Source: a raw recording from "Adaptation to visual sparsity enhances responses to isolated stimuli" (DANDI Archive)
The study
The authors use two-photon microscopy to image genetically targeted neurons of the motion-vision pathways in the optic lobe of living, head-fixed fruit flies viewing light and dark patterns. They ask whether and how these neurons adapt to stimulus sparsity, that is, whether contrast changes are rare and isolated or dense.

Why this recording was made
It is one of many covering several cell types, not chosen for what it shows, and may be uneventful. Mi1 neurons (ON-pathway medulla cells) express GCaMP6f (brighter = more calcium; listed genotype +;UASGC6f;R19F01) in a female 2-7 days old. One optical plane. Top: fluorescence. Bottom: difference from each pixel's median over the clip (grey none, white brighter, black dimmer). The clip is the first minute of about 8 min, 0 to 59.69 s, 195 frames about 0.31 s apart, each averaging 4 raw frames at a stated 13 frames/s (the file also carries a conflicting rate of 3). Background was subtracted, images smoothed and contrast fixed. No bleaching correction. Stimulus identity and times, scale and orientation are not recorded. Speckle is photon noise; paired black and white edges may be tissue motion; faint stripes may be stray stimulus light.

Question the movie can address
Does Mi1 calcium signal change during this minute, and if so where, when and in what direction?

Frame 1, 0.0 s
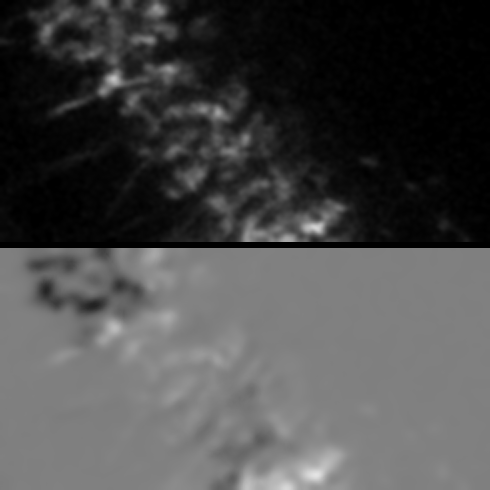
Mi1 neurons repeat once per medulla column, so their array forms a retinotopic map: neighbouring cells view neighbouring points in space. From other work, photoreceptors drive L1, which releases glutamate and inhibits Mi1. Light hyperpolarizes L1, relieving that inhibition, so Mi1 depolarizes, calcium enters and GCaMP6f brightens. Mi1 arborizes mainly in medulla layers M1, M5 and M9/10, and its cholinergic terminals excite the direction-selective T4 cells. The study asks whether these responses depend on how sparse contrast changes are; here we can ask only where and when calcium shifts.

The plane cuts a band of lumpy Mi1 arbors, probably one layer crossing several columns, with thin neurites running out from one side. I can't tell which layer it is, or assign each clump to a single cell.

Calcium is already uneven along the array. Arbors at one end, including a ring-like cluster, sit below their median for the minute, while those at the opposite end and a bright varicosity on a neurite near the ring sit above theirs. The differences largely follow the arbors, consistent with local visual drive reaching different columns, though tissue displacement could contribute. Bleaching alone would make an opening frame brighter everywhere, so it does not explain the dim end.

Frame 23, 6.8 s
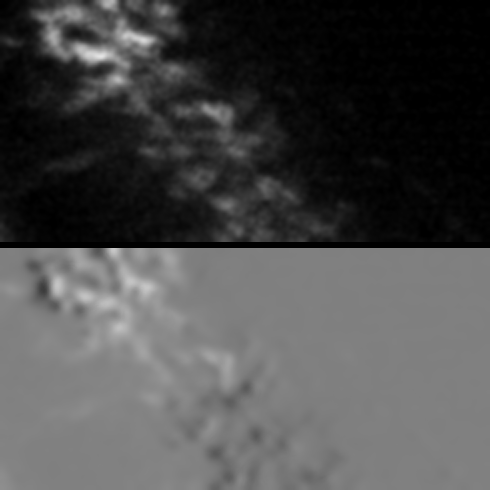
Mi1 calcium rises twice along the whole visible array in these first seconds, at 0.3 s and 4.0 s, with an uneven plateau between. At 0.3 s every region brightens for one frame and largely falls back by 0.6 s. From 0.6 to 3.4 s mid-array arbors climb to roughly 60 to 70% above their median, the varicosity and neighbouring arbors stay about double theirs, and the far end slowly declines. At 3.7 to 4.0 s all regions rise together: the varicosity and outermost far-end arbors triple and the ring gains about two-thirds. Calcium drains by 4.6 to 4.9 s, and nearly every arbor then lies below its median until 6.5 s.

The 4.0 s rise is nearly synchronous, as expected if a widespread light increment released many columns from L1's inhibition. The 0.3 s rise comes so soon after recording starts that switching on the laser or screen could have caused it. The reversals rule out bleaching as the main cause. The ring's outline is still changing until about 3.4 s, so its early dimness may partly be an unsettled focal plane.

At 6.8 s the ring end, its varicosity and adjoining arbors brighten again while the middle and far end stay low. The brain has shifted sideways and the arbors blur, but the ring end's gain is more than that shift would give, so calcium is probably rising there.

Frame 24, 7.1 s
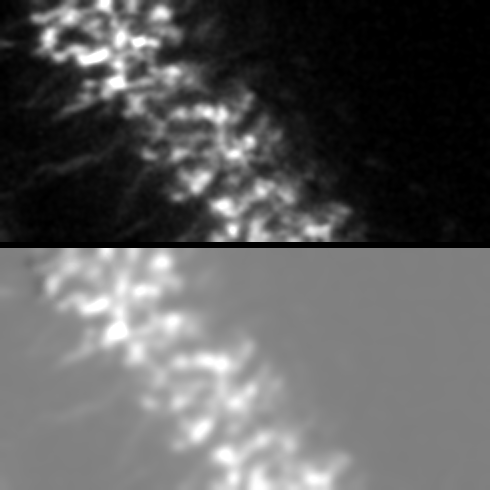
Mi1 calcium now jumps along the whole visible array within one frame, about 0.3 s. Arbors in the middle and at the far end, 10 to 35% below their median at 6.8 s, now sit at about double it or more, and the ring end, already rising at 6.8 s, climbs further. The ring end therefore leads, by less than one frame. This is what neighbouring columns would do if a widespread light increment relieved L1's inhibition slightly earlier at the ring than elsewhere. Each frame averages about 0.3 s, so the true speed across columns is hidden.

The arbors and thin neurites are sharp again, so the tissue has probably settled back into the plane. Refocusing adds some brightness, but the gain is nearly all positive, with few paired edges, which favours a real calcium rise. Stray stimulus light is unlikely because the gain follows the arbors; dark surroundings alone would not exclude it, since each frame's background was subtracted. The preceding movement could mark an arousal change, but another fly's Mi1 recording from this study rises at almost the same time, which favours a shared stimulus.

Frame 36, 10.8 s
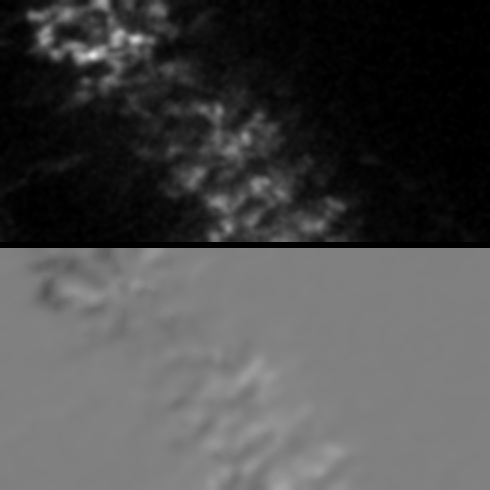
Mi1 arbors give up the array-wide calcium rise in two phases. About half of the excess over the median is gone by 7.7 s. At 8.3 s the decline briefly reverses, most clearly in the middle, where two clumps nearly double their remaining excess, and the rest drains away more slowly until most arbors are close to their median at 10.2 to 10.8 s. The fall is shared but uneven: some mid-array clumps are near baseline by 9 s, while the ring end stays raised until 10.2 s and the outermost far-end arbors remain about a third above their median.

The fast phase fits the brief Mi1 response to a light increment, with calcium channels closing and pumps and exchangers clearing calcium. GCaMP6f usually decays within several hundred milliseconds, so the slower tail probably reflects continuing or repeated drive, and the rebound at 8.3 s makes slow clearance alone less likely. Arbors largely keep their pattern while dimming, which supports calcium decline over loss of focus, but paired edges at 9.5 and 10.8 s make the ring's final small drop uncertain.

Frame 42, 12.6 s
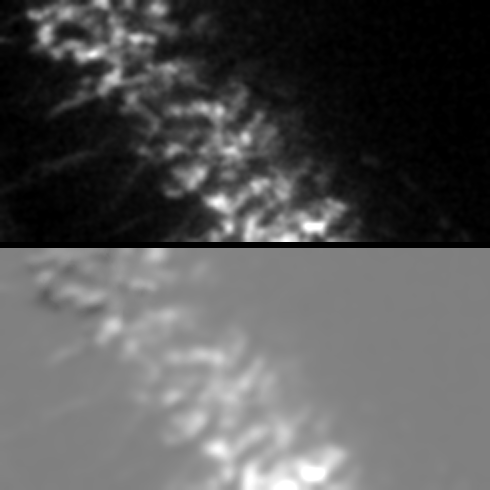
Mi1 calcium jumps again along most of the array, about 5.5 s after the previous jump, and the far end leads it. Until 12.3 s most arbors rest near their median, but the outermost far-end arbors climb from about 30% above theirs at 11.7 s to about double at 12.3 s. At 12.6 s middle and far-end arbors brighten together, most strongly at the far end, where calcium signal is more than three times its median, and thin neurites near the ring also light up. The ring cluster itself gains little, with mixed bright and dark edges.

The arbors keep their shape and position through the jump, and no blur precedes it this time. That makes a real calcium rise more secure and shows it needs no visible movement beforehand. The repeat fits another widespread light increment releasing Mi1 from L1's inhibition. The far end's early start suggests that columns were reached at different times, with the ring's not yet reached or weakly driven, though differences in indicator level or focus could contribute. Two such events cannot establish a stimulus period or adaptation.

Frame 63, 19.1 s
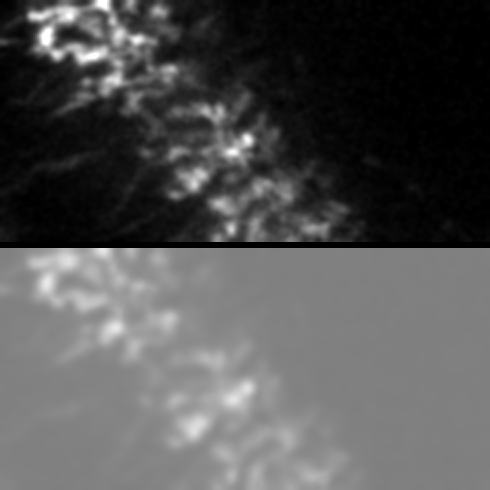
Mi1 arbors complete the second calcium rise, lose it, and then mount a third with a different spatial pattern. The ring end and varicosity peak at 12.9 s, one frame after the outermost far-end arbors, so the ring's columns were driven later rather than weakly. By 13.5 s the whole array is falling. Most arbors are near their median by 14.8 s, the far end last, and the middle dips slightly below by 16 s.

At 16.9 s two mid-array clumps dim by about a quarter and recover by 17.2 s. These same clumps are among the most strongly raised at 19.1 s, when calcium is up along the whole array after a near-baseline 17.8 s. Local darkening that strengthened L1's inhibition could explain the brief dip, and a later light increment the rise.

At 19.1 s the ring end and middle have the larger gains and the far end lags, the reverse of 12.6 s. Fixed differences in indicator level cannot produce that swap, and the arbors hold their shape, so column-specific visual timing or contrast is more likely. Adaptation could contribute, but cannot be judged without stimulus times.

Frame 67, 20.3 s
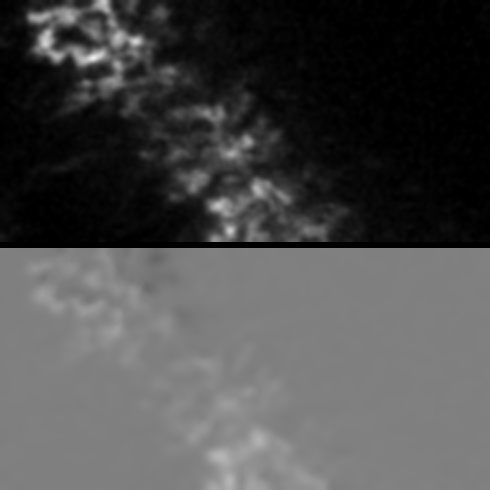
Mi1's third calcium rise was still building at 19.1 s. It peaks along the whole visible array at 19.4 s, then mostly drains within about 0.9 s. The far end, lagging at 19.1 s, joins fully by 19.4 s and falls last, staying clearly above its median at 20.3 s while mid-array arbors are almost back to theirs. The columns therefore differ more in timing than in strength. The second rise reached the far end before the ring; this one favours the ring and middle first, perhaps because light increments crossed the columns in a different order.

This quick decay fits a brief drive followed by calcium clearance and GCaMP6f unbinding. It makes slow clearance a weaker explanation for the long tail after 7.1 s and favours continued drive there.

Arbors beside the ring dip slightly below their median at 20.3 s, possibly from renewed L1 inhibition, though mixed edges nearby leave a small tissue shift possible.

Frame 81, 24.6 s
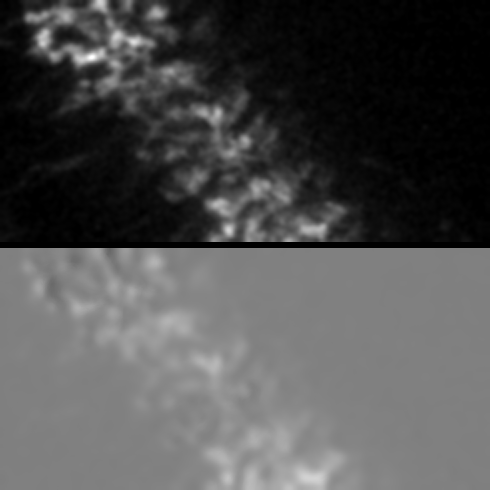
Mi1 calcium passes through a patchy phase in which neighbouring groups of arbors rise and fall separately, and then climbs along most of the array for a fourth time. The third rise has gone from the ring by 20.9 s; a small gain follows beside the ring and at the outermost far end at 21.5 s, and the far end is below its median by 22.5 s. At 23.1 s one mid-array clump brightens, with a fainter gain beside the ring, while the outermost far-end arbors lie about a third below their median. By 24.0 s that clump has faded and arbors on either side of it have risen.

Between 24.0 and 24.6 s the outermost far-end arbors swing from below their median to the strongest gain, and arbors between the ring and middle also rise strongly. The ring's mixed edges suggest slight displacement, so its gain is less certain.

This mosaic fits local light and dark contrast reaching different columns, with darkening strengthening L1's inhibition before an increment lifts it. The arbors stay about as sharp as usual through this phase, and a uniform focus change would not make neighbouring clumps alternate.

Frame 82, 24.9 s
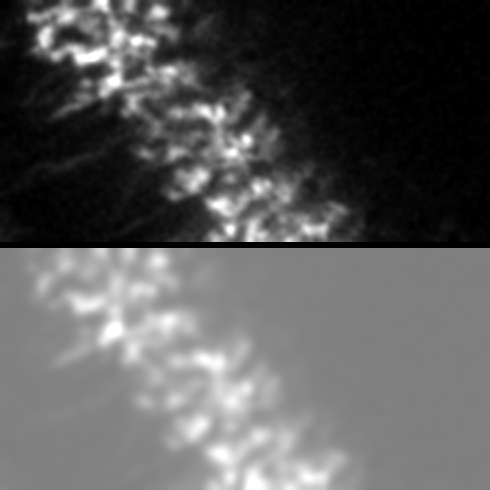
Mi1's fourth calcium rise is still building and now takes in the whole visible array. The outermost far-end arbors, already strongly raised at 24.6 s, increase their excess by about half, while mid-array clumps that were only slightly raised climb steeply to more than double their median. The ring, whose gain was uncertain, is now above its median almost throughout. The varicosity beside it changes most, and the neurite attached to it lights up, so calcium rises in the thin process as well as the arbor.

The far end therefore leads by roughly one frame, the order of the second rise and opposite to the third. A widespread light increment releasing columns from L1's inhibition at slightly different times would explain this. If the increment fell within the 24.6 s average, line-by-line scanning could account for a small part of the lag.

Arbors also look sharper, so refocusing may add to the gain, but it is nearly all positive and shows few paired edges, which favours calcium.

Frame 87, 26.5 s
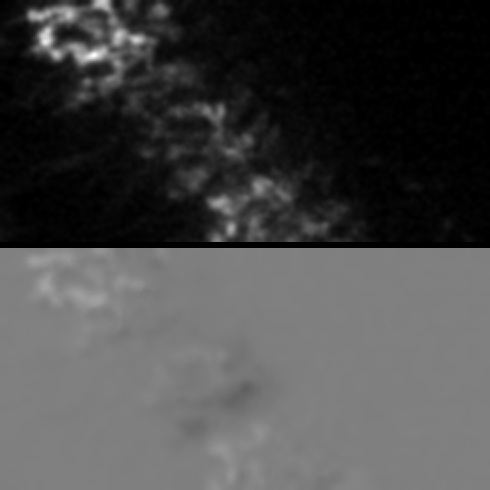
Mi1's fourth calcium rise leaves the array in roughly the order it arrived. The ring end and varicosity climb further to a peak at 25.2 s, when middle and far-end arbors are already falling. The ring end therefore peaks about two frames after the far end's strong rise, too long a lag for line-by-line scanning. This fits light increments reaching these columns successively, though the early gain between ring and middle at 24.6 s argues against a simple sweep.

Calcium falls steeply to 25.8 s, then more slowly. The ring is still moderately raised at 26.5 s and some far-end arbors slightly so, probably from later or continuing drive.

Two mid-array clumps instead drop below their median from 25.8 s and stay there, as two did at 16.9 s. Arbors hold their shape, favouring a real calcium dip: local darkening could be strengthening L1's inhibition, or these cells may be undershooting after their response.

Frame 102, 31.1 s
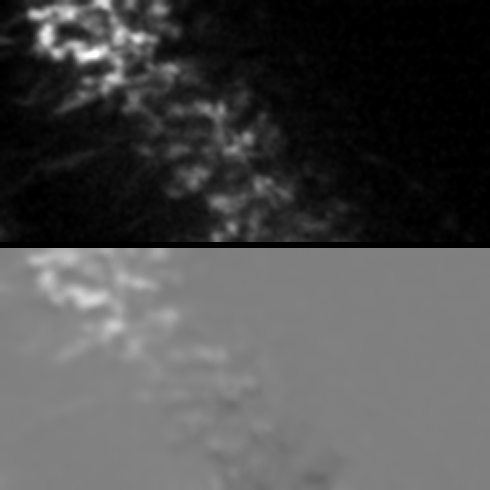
Mi1 calcium begins a fifth rise, led by the ring end. The ring's leftover excess is gone before 28.9 s. The mid-array dip, about 40% below median near 28.0 s, softens at 28.9 s, returns at 29.2 to 29.5 s and has largely lifted by 30.8 s. Arbors and the varicosity beside the ring brighten briefly at 29.8 s and are back near their median by 30.5 s, but paired edges at 29.5 and 30.2 s point to tissue shift, so that gain is uncertain. By 31.1 s the ring's gain is nearly all positive, adjoining arbors and neurites brighten, the middle stays close to its median and the outermost far-end arbors sit about a third below theirs.

This gradient resembles 19.1 s, about 12 s earlier. The far-end-first rises at 12.6 and 24.6 s are also 12 s apart. The array is therefore probably following a repeating stimulus that reaches columns in alternating order, perhaps a light increment crossing in opposite directions. The ring's early brightening at 6.8 s fits this sequence, so it was probably more calcium than displacement. Whether the far end will follow is not yet visible.

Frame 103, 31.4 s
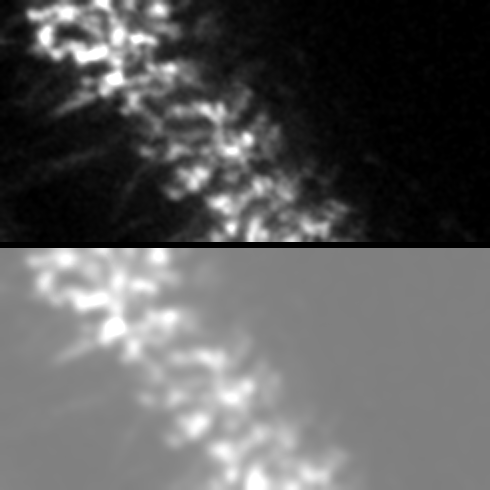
Mi1's fifth calcium rise now spans the whole visible array, so the far end does follow the ring, within about one frame. The outermost far-end arbors swing from below their median to a strong gain, and mid-array arbors that had risen only weakly climb steeply. The ring end climbs further, with one of the largest gains at the varicosity beside it.

This repeats the ring-first sequence that filled the array at 7.1 and 19.4 s, strengthening the case for a stimulus cycle of about 12 s. Light increments probably lift L1's inhibition from the ring's columns first, then the rest. The far end's preceding dip may reflect darkening just before its increment. A fixed line-scan delay could not produce both this order and the far-end-first order.

Arbors keep their positions and the gain is almost entirely positive, favouring calcium, although slightly sharper focus may add to it. Response size cannot be compared for adaptation until this rise peaks.

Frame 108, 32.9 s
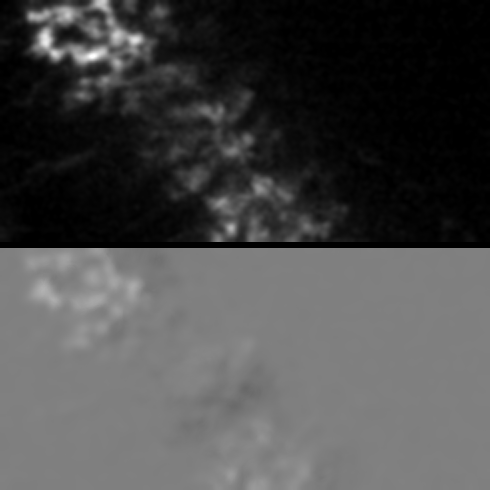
Mi1 arbors shed the fifth calcium rise at different rates along the array. The rise has peaked by 31.4 to 31.7 s. Mid-array arbors lose most of their excess by 32.0 s and are near their median at 32.3 s, and the varicosity beside the ring also falls steeply. That speed fits a brief drive followed by calcium clearance and GCaMP6f unbinding. The ring declines more slowly, still about a third above its median at 32.3 s and a fifth above at 32.9 s. The outermost far-end arbors are about two-thirds above theirs at 32.3 s but back to it by 32.9 s. Both ends probably still receive some excitatory drive after the middle has lost it.

A mid-array group drops below its median from 32.6 s and deepens by 32.9 s, much as one did after the fourth rise. The arbors keep their shape while the ring stays raised, so a uniform focus change or bleaching is unlikely. Local darkening restoring L1's inhibition or a post-response undershoot could explain it.

The ring had lost its third rise by a similar delay, so matching onset order does not mean these two events were identical.

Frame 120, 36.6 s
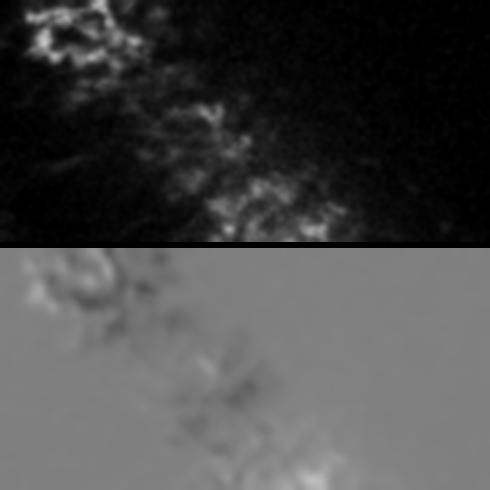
Mi1 calcium starts a sixth rise, this time in the outermost far-end arbors. Those arbors are about 40% below their median at 36.0 s and strongly above it at 36.6 s, while most mid-array arbors are still at or below theirs. This rise falls about 12 s after the far-end-led rise at 24.6 s, as the proposed cycle predicts, so a repeating stimulus with alternating entry order now looks more likely. The far end also lay below its median before that rise, but here the middle and the arbors beside the ring are 20 to 45% low too at 36.0 to 36.3 s. The dip is therefore not specific to the leading columns; darkening through L1 or the tissue shift at 35.7 s could contribute.

Before this, the ring's slow tail has drained by 33.5 s, so the continuing drive after the fifth rise was brief. A mid-array clump brightens weakly at 35.1 to 35.4 s and dims again by 36.0 s, much as one did at 23.1 s, but mixed edges make this tentative.

The ring's paired bright and dark edges at 36.6 s suggest a tissue shift, so its calcium is uncertain. The far-end gain is nearly all positive, favouring calcium there. Whether the rise will spread is not yet visible.

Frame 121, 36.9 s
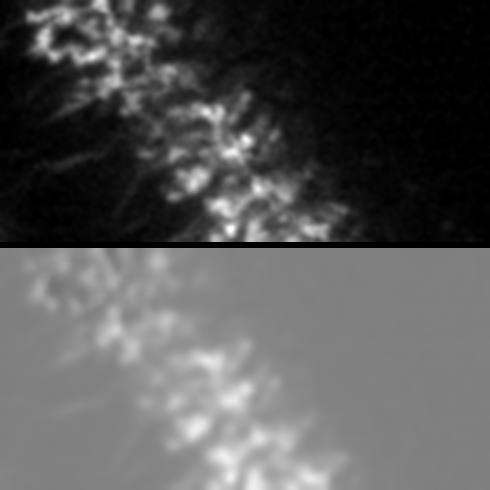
Mi1's sixth calcium rise spreads from the far end through the whole visible array within one frame. Mid-array clumps that were at or below their median at 36.6 s change most and now sit at more than double it, so this dip, like earlier ones, was quickly reversed. The outermost far-end arbors, already raised, still climb, to about two and a half times their median. Calcium also rises in arbors beside the ring and in thin neurites. The ring's paired edges have given way to a modest, mostly positive gain, so its columns are probably only starting to respond.

This repeats the far-end-first order of 24.6 to 24.9 s, strengthening the case for a cycle of about 12 s in which light increments release these columns from L1's inhibition in alternating order. Clumps brighten in place with few paired edges, favouring calcium, although the sharper neurites mean settling focus may add to it. Whether the ring peaks last, as in the fourth rise, is not yet visible.

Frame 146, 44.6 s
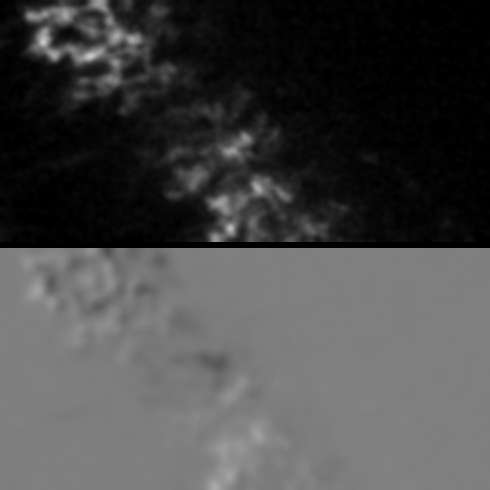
Mi1 arbors complete and lose the sixth calcium rise, then mount a seventh that enters from the ring. The ring and varicosity peak at 37.2 s, when the outermost far-end arbors are already falling, so the ring is last, as in the fourth rise. By 38.2 s the far-end leaders are about a quarter below their median, while two mid-array clumps hold out until about 39 s. Paired edges from 40.0 to 41.2 s show a tissue shift. At 41.5 s the outermost far-end arbors brighten briefly on their own.

At 43.4 s the ring end is strongly raised and the middle partly, but the outermost far-end arbors are barely above their median. At 43.7 s the whole array peaks, with the far end joining fully. This ring-first rise comes about 12 s after the fifth and supports the proposed cycle of light increments. By 44.6 s the ring has fallen back to mixed edges while some far-end arbors stay about a quarter raised, probably reflecting later drive there.

One mid-array clump is about 40% below its median at 42.2 s, doubles it at 43.7 s, and is as low again by 44.6 s while a neighbour stays near its own. A dip before the response cannot be undershoot from that response, so local darkening through L1 is more likely there.

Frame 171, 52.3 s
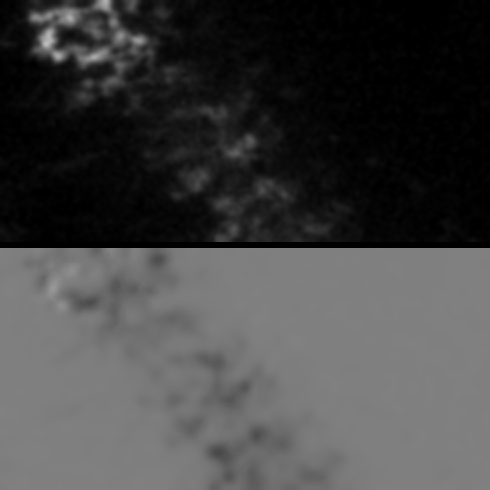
Mi1 arbors complete an eighth calcium rise, and it reaches the ring last. Before it, calcium is low along most of the array: from 45.8 to 48.0 s the ring end and much of the middle lie 20 to 50% below their median. By 48.6 s middle and outermost far-end arbors brighten while the ring shows only mixed edges. The far end climbs steeply at 48.9 s, the whole array is raised at 49.2 s, and the ring and varicosity peak at 49.5 s as the middle and far end fall back. This comes about 12 s after the far-end-led rise at 36.6 s, so it extends the proposed cycle, with light increments probably releasing successive columns from L1's inhibition.

At 49.8 s only the ring end remains clearly raised, by 51.1 s the rise has drained, and at 52.3 s middle and far-end arbors lie about half below their median. The low before the rise reversed quickly, so bleaching alone cannot explain it; local darkening or post-response undershoot could. The later low may also include slow bleaching, and arbors shift sideways between 49.8 and 52.0 s, which makes the ring's paired edges unreliable. A lower baseline here is not evidence of adaptation.

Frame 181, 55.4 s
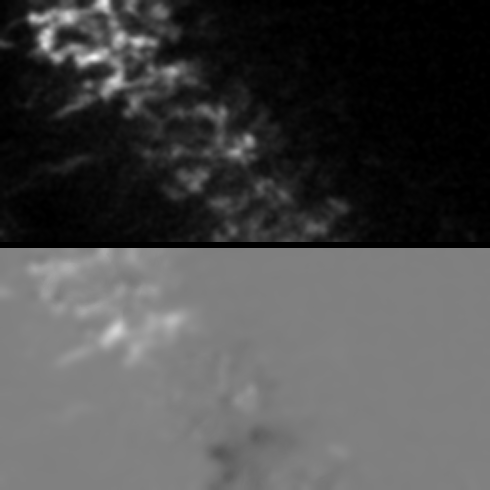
Mi1 arbors start a ninth calcium rise, led by the ring end. The ring lies about 15 to 30% below its median from 52.6 to 55.1 s, and by 55.4 s is above it almost throughout. The varicosity beside it, its neurite and adjoining arbors gain most, having begun to rise at 55.1 s, while the middle only reaches its median and two clumps toward the far end stay more than a third below theirs.

This closely resembles 31.1 s and comes about 12 s after the seventh rise, as the proposed cycle predicts. The ring's low lasts about 2.5 s and does not clearly deepen just before its response, so it need not be a darkening tied to the increment; undershoot, local contrast or slow bleaching could hold it there. The increment itself probably lifts L1's inhibition from the ring's columns first.

A brief partial brightening at 53.2 s, strongest beside the ring but present along the array, mostly fades by 53.8 s and could be a small focus change or weak drive. Sharper neurites mean refocusing may add to the final gain, but the still-dim clumps argue against focus alone. Whether the far end follows is not yet visible.

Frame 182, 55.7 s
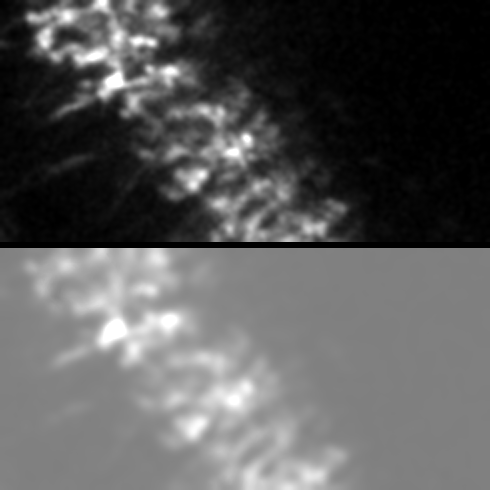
Mi1's ninth calcium rise now takes in the whole visible array, so the far end does follow the ring, within about one frame. Mid-array clumps that had risen only weakly climb steeply, and the two clumps that were below their median at 55.4 s are now above it. The ring gains further, and the varicosity beside it shows one of the largest increases.

This repeats the 31.1 to 31.4 s sequence about 24 s later, or two proposed cycles, so the roughly 12 s stimulus period and its ring-first entry look well supported. Light increments probably lift L1's inhibition from the ring's columns slightly before the others. The two clumps had been mostly low since about 51 s, so their low level is not specific to the moment before the increment, though the reversal within one frame shows they could still respond strongly.

Arbors brighten in place with almost no paired edges, favouring calcium, though sharper focus may add some. A strong array-wide rise this late shows that neither bleaching nor adaptation has abolished the response; a partial decline cannot be judged before the peak is known.

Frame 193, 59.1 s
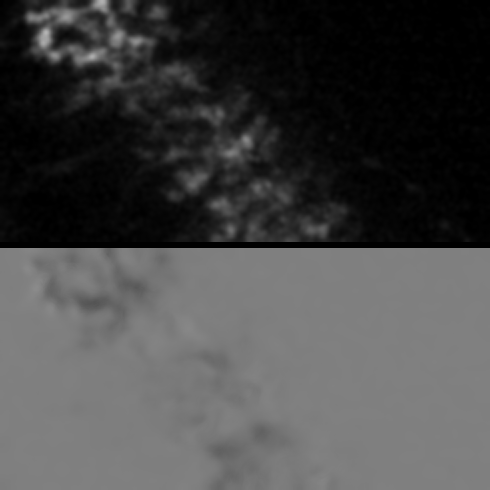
Mi1 arbors shed the ninth calcium rise quickly, then pass through a patchy low phase. By 56.3 s, about 0.6 s after the array-wide gain, most of the excess is gone, which fits a brief drive ending, followed by calcium clearance and GCaMP6f unbinding. The varicosity and arbors beside it stay raised until 57.2 s, then fade by 57.8 s. One mid-array group brightens again from 57.2 to 58.5 s while neighbours on both sides dip, then falls by 59.1 s. A uniform focus change or bleaching would not produce that contrast, so local increments and darkening probably alternate across columns.

The fifth rise, about 24 s earlier, left mid-array arbors dipping at the comparable delay, so the cycle repeats its main rises but not every local detail.

At 59.1 s the ring and some far-end clumps lie below their median. Local darkening, undershoot or slow bleaching could contribute, and faint paired edges at the ring leave a small shift possible. The next predicted rise, near 60.6 s, falls after this clip, and adaptation remains untested.

